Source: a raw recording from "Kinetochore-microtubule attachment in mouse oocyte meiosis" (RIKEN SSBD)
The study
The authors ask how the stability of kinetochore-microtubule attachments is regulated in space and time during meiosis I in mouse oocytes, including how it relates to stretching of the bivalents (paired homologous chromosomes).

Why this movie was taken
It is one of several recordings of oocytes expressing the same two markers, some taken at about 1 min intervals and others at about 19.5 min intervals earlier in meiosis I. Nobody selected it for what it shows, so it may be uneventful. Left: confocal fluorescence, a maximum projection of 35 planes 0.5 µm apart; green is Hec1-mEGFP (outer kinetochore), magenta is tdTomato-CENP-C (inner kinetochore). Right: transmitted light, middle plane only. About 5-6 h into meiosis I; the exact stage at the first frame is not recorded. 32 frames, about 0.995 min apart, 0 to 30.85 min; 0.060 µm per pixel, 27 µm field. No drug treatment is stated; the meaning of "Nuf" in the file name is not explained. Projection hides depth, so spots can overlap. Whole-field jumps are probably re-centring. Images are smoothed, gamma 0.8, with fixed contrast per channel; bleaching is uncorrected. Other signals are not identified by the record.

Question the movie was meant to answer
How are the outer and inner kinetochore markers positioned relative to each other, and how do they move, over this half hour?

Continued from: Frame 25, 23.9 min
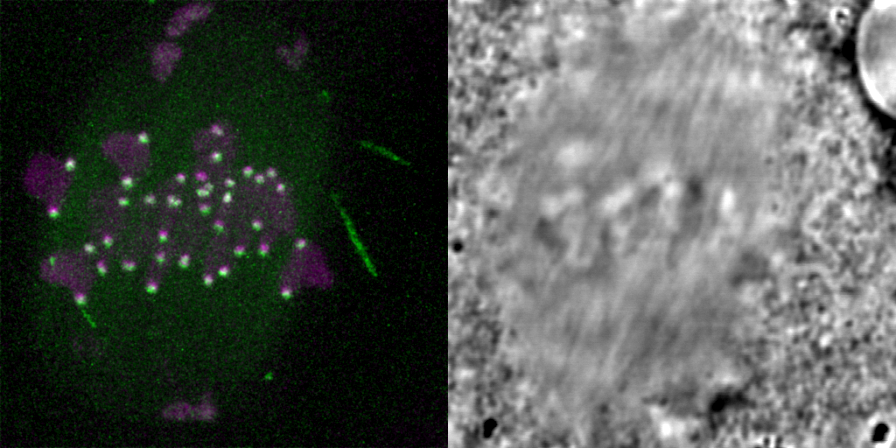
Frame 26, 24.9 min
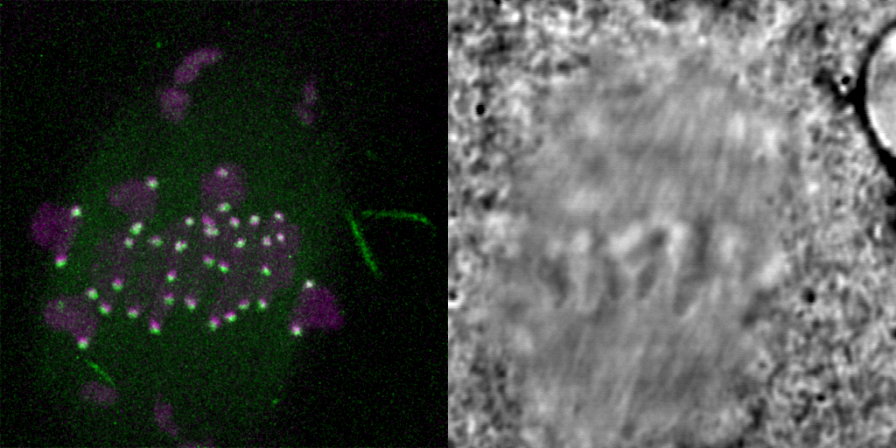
The spindle is now letting the displaced bivalents beside one edge slide back, reversing the excursion first seen at 21.9 min. After discounting the shared field displacement, two lower-row kinetochores there move about 0.7-0.9 µm away from the off-band pole. Most of the four-kinetochore group opposite moves the same way, though unequally, and one member stays nearly still. This fits whole bivalents moving back as their opposing fibres change length, probably in an oscillation, although kinetochore pairing is uncertain.

The off-band outermost and innermost Hec1/CENP-C spots stay put, about 3.0 µm apart, while the middle one moves about 0.5 µm toward the band. That again favours a separate bivalent for the middle spot. The edge bivalents measure about 3.2 and 2.9 µm, so opposing pull probably persists. The edge-to-edge row tilts back by about 2.5°, undoing most of the turn at 23.9 min, while the polar tdTomato bodies do not clearly follow; a small opposite shift of the two edge bivalents could therefore account for it.

The thin Hec1-channel rod is now about 1 µm from the kinetochore it lay beside, arguing against stable attachment. Hec1 stays with CENP-C, without anaphase.

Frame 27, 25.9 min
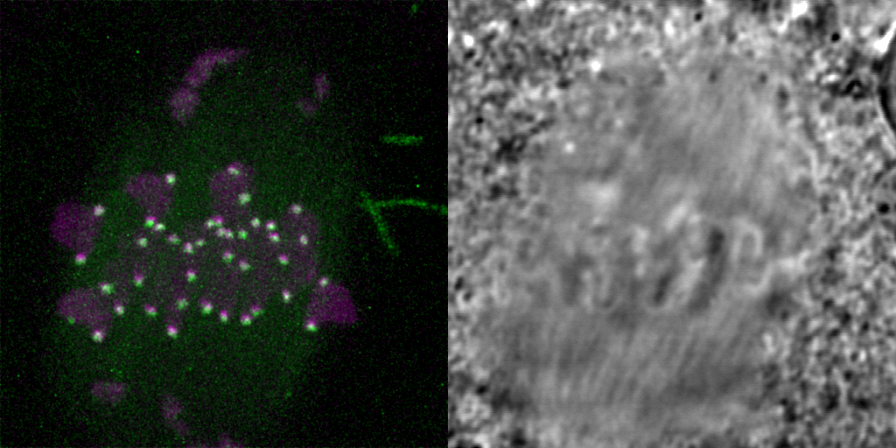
The spindle stops turning and keeps its bivalents loaded while kinetochores make short, unequal moves along its axis. After allowing for the shared displacement, the edge-to-edge row shows essentially no further tilt. The edge bivalents measure about 3.1 and 2.8 µm between kinetochores, so opposing pull probably persists.

Off the band, the middle Hec1/CENP-C spot reverses, moving about 0.4 µm poleward while the outermost hardly moves along the axis. Their spacing falls from about 2.1 to 1.8 µm, so the earlier inward steps look like part of an excursion, not congression. In the band, several lower-row kinetochores shift about 0.5 µm away from the off-band pole, but others do not, as expected if fibres lengthen and shorten independently.

An open, loop-shaped chromatin outline appears in transmitted light, perhaps a bivalent joined at two chiasmata, though a depth change probably brought it into view. The thin rod near the spindle edge is gone, and the outside pair drifts independently of the chromosomes. Hec1 stays with CENP-C, and homologs have not separated.

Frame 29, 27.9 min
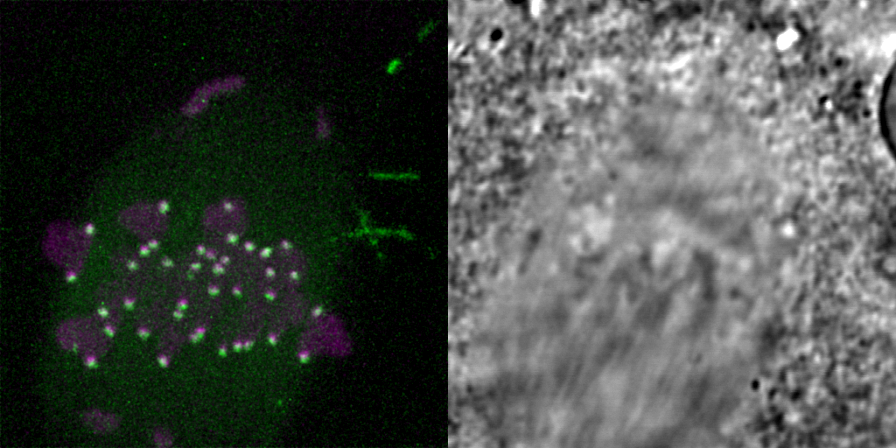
The spindle draws its off-band chromatin toward the band while the edge bivalents stay stretched, at about 3.1 and 2.8 µm between kinetochores. Discounting the shared displacement, the outermost and innermost off-band kinetochores both move about 0.5-0.6 µm inward, mostly in the second minute, and stay about 3.1 µm apart. The innermost can still be followed by its weak Hec1 relative to CENP-C. This again fits one bivalent translating as a unit, probably through unequal growth and shortening of opposing fibres. The middle spot moves farther, about 0.9 µm in two similar steps, so its distance from the outermost rises from 1.8 to about 2.0 µm. Earlier inward moves reversed, so this is not yet evidence of congression.

The spindle also resumes a small turn: the edge-to-edge row tilts about 2° more, mostly in the first minute, and the upper-pole tdTomato body shifts sideways accordingly.

In transmitted light, the chromatin loop disappears and the fibres look more slanted than that turn explains, so depth or tilt has probably changed, which could also foreshorten the apparent inward movement. Hec1 stays with CENP-C, and homologs have not separated.

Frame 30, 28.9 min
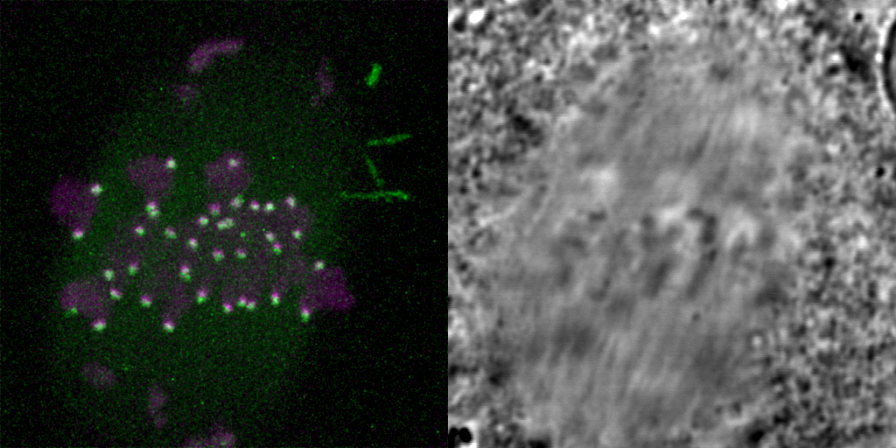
The spindle stops its off-band chromatin moving toward the band and keeps its bivalents loaded, again without anaphase. Discounting a shared displacement of about 2.6 µm, the outermost off-band Hec1/CENP-C spot slips only about 0.1 µm poleward, while the middle one goes about 0.4 µm farther toward the band. Their spacing widens from 1.9 to 2.4 µm, so the joint movement at 27.9 min does not show they are one bivalent.

On the side away from this chromatin's nearer edge, several lower-row kinetochores shift about 0.3-0.5 µm away from the off-band pole; others barely move, probably because individual fibres change length unequally.

One edge bivalent lengthens from about 2.8 to 3.0-3.1 µm and the other stays near 3.0 µm, fitting persistent opposing pull. Their row stops tilting but shortens by roughly 0.4 µm. That, with hooked chromatin returning in transmitted light, suggests a changed depth or tilt, which could explain part of these small shifts. Hec1 stays with CENP-C.

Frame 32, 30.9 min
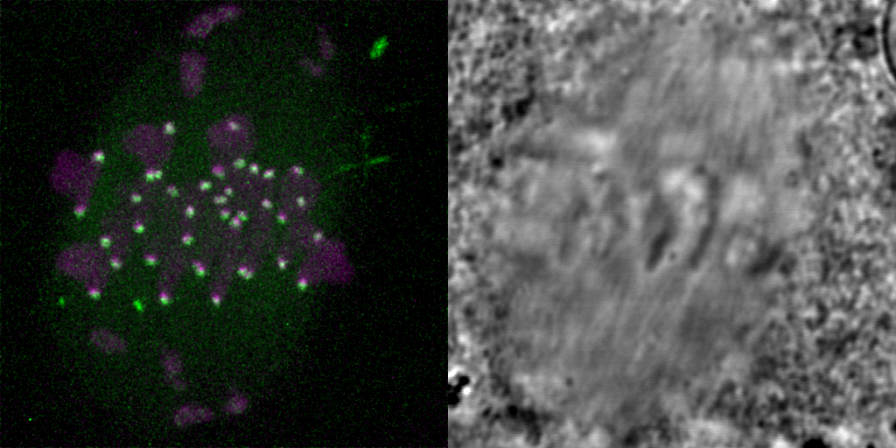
The spindle ends the half hour still in meiosis I, with bivalents loaded and single kinetochores moving unequally. One lower-row kinetochore moves roughly 1.2-1.5 µm away from the off-band pole by 29.9 min, then nearly holds position. Most lower-row neighbours move much less, so this is probably a local fibre-length change, though its partner cannot be identified.

The off-band chromatin loses much of its recent gain toward the band in the last minute: its outermost, middle and innermost Hec1/CENP-C spots slip about 0.4, 0.6 and 0.6 µm poleward. The neighbouring bivalent translates a few tenths of a micrometre the same way, its kinetochores staying near 3.0 µm apart. This again favours excursions under tension over congression.

One edge bivalent stretches from 2.9 to about 3.4 µm, mainly in the last minute, while the other dips to about 2.6-2.7 and recovers to about 3.0 µm; changing tension or depth tilt could explain both. A new Hec1-channel body lacking CENP-C drifts independently.

Over the movie Hec1 stays with CENP-C, apart from single-frame gaps at one off-band kinetochore. Once the shared channel offset is removed, it lies on average slightly poleward of CENP-C at both ends of the edge bivalents. Homologs never separate.

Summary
In meiosis I the spindle pulls the homologs of each bivalent toward opposite poles, and chiasmata and cohesion resist. This spindle was already bipolar at 0 min, with most bivalents in a mid-spindle band. The edge bivalents stayed stretched, with kinetochores roughly 2.5-3.5 µm apart, while other bivalents made short, often reversible axial moves (0-10, 15.9-18.9 and 21.9-24.9 min). These probably reflect unequal growth and shortening of opposing fibres, which the movie does not show directly. The spindle rocked: its chromosome row turned about 7° by 7 min and back by 9 min, then about 3° at 23-24 min, mostly undone a minute later. Two clearer kinetochore rows appeared near 18.9-20.9 min but did not persist in full order.

The largest excursion was off the band. A pair of kinetochores there kept about 2.6-3.5 µm between them throughout, so they are probably the two ends of one stretched bivalent. The pair moved roughly 2 µm toward the band by 7 min, passed a third, Hec1-rich kinetochore, and returned most of the way by 10 min. It came inward again between about 13 and 21 min, then held within about 0.5 µm either way. Homologs never separated, so the oocyte remained before anaphase, probably in late prometaphase or early metaphase.

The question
The movie answers largely. Most of the visible Hec1 displacement, about 0.12-0.13 µm in one fixed image direction, is channel offset: two sister oocytes with differently oriented spindles show nearly the same shift. Comparing opposite ends of a bivalent cancels it. Averaged over the half hour, Hec1 lies about 0.06 and 0.09 µm poleward of CENP-C in the two edge bivalents, as expected for the outer layer. This is a projected mean below the resolution of single spots. The layers move as one unit. The only clear exception is one off-band kinetochore nearly lacking Hec1 at 0 and 23.9 min, probably a sampling gap because Hec1 is present in the adjoining minutes. Paired kinetochores translate while keeping their spacing (3.0, 0-10 and 15.9-17.9 min), ride spindle rotation (5-9 and 23.9 min) and make unequal individual moves (29.9 min). Pairing in the crowded band stays uncertain in projection. Attachment stability itself was not measured.

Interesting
First, edge bivalents keep their chromatin outside the line joining their kinetochores (0, 9, 18.9, 23.9, 30.9 min), and bivalents at the spindle edge in sister oocytes do too. Microtubules may exclude or push chromosome arms outward. I am confident of the arrangement, not the cause. Labelling microtubules in 3D and inhibiting chromokinesins would test it.

Second, the off-band bivalent went from roughly 9 to 6 µm from the row joining the edge bivalents, which could be congression through oscillations with an inward bias. Confidence is low to moderate, because the size of the approach depends on the reference. It is about 2.5 µm against the fitted band and smaller and irregular against the polar tdTomato bodies, since the edge row itself shifted about 2 µm toward the off-band pole relative to those bodies. Tracking in the original z-stacks with labelled poles would separate congression from band drift. In somatic cells CENP-E mainly initiates congression and contributes little to later movement (PMC12540835), so chromokinesin inhibition may be the more telling test here.

Third, tdTomato bodies without kinetochore spots persist near both poles, and Hec1-channel rods come and go; both also occur in sister oocytes, so they are not peculiar to this cell. The bodies could be CENP-C aggregates or reporter associated with microtubule-organising centres. I am confident they are there, not of their identity. Pericentrin and DNA staining, lower expression and a tdTomato-only control would distinguish these.

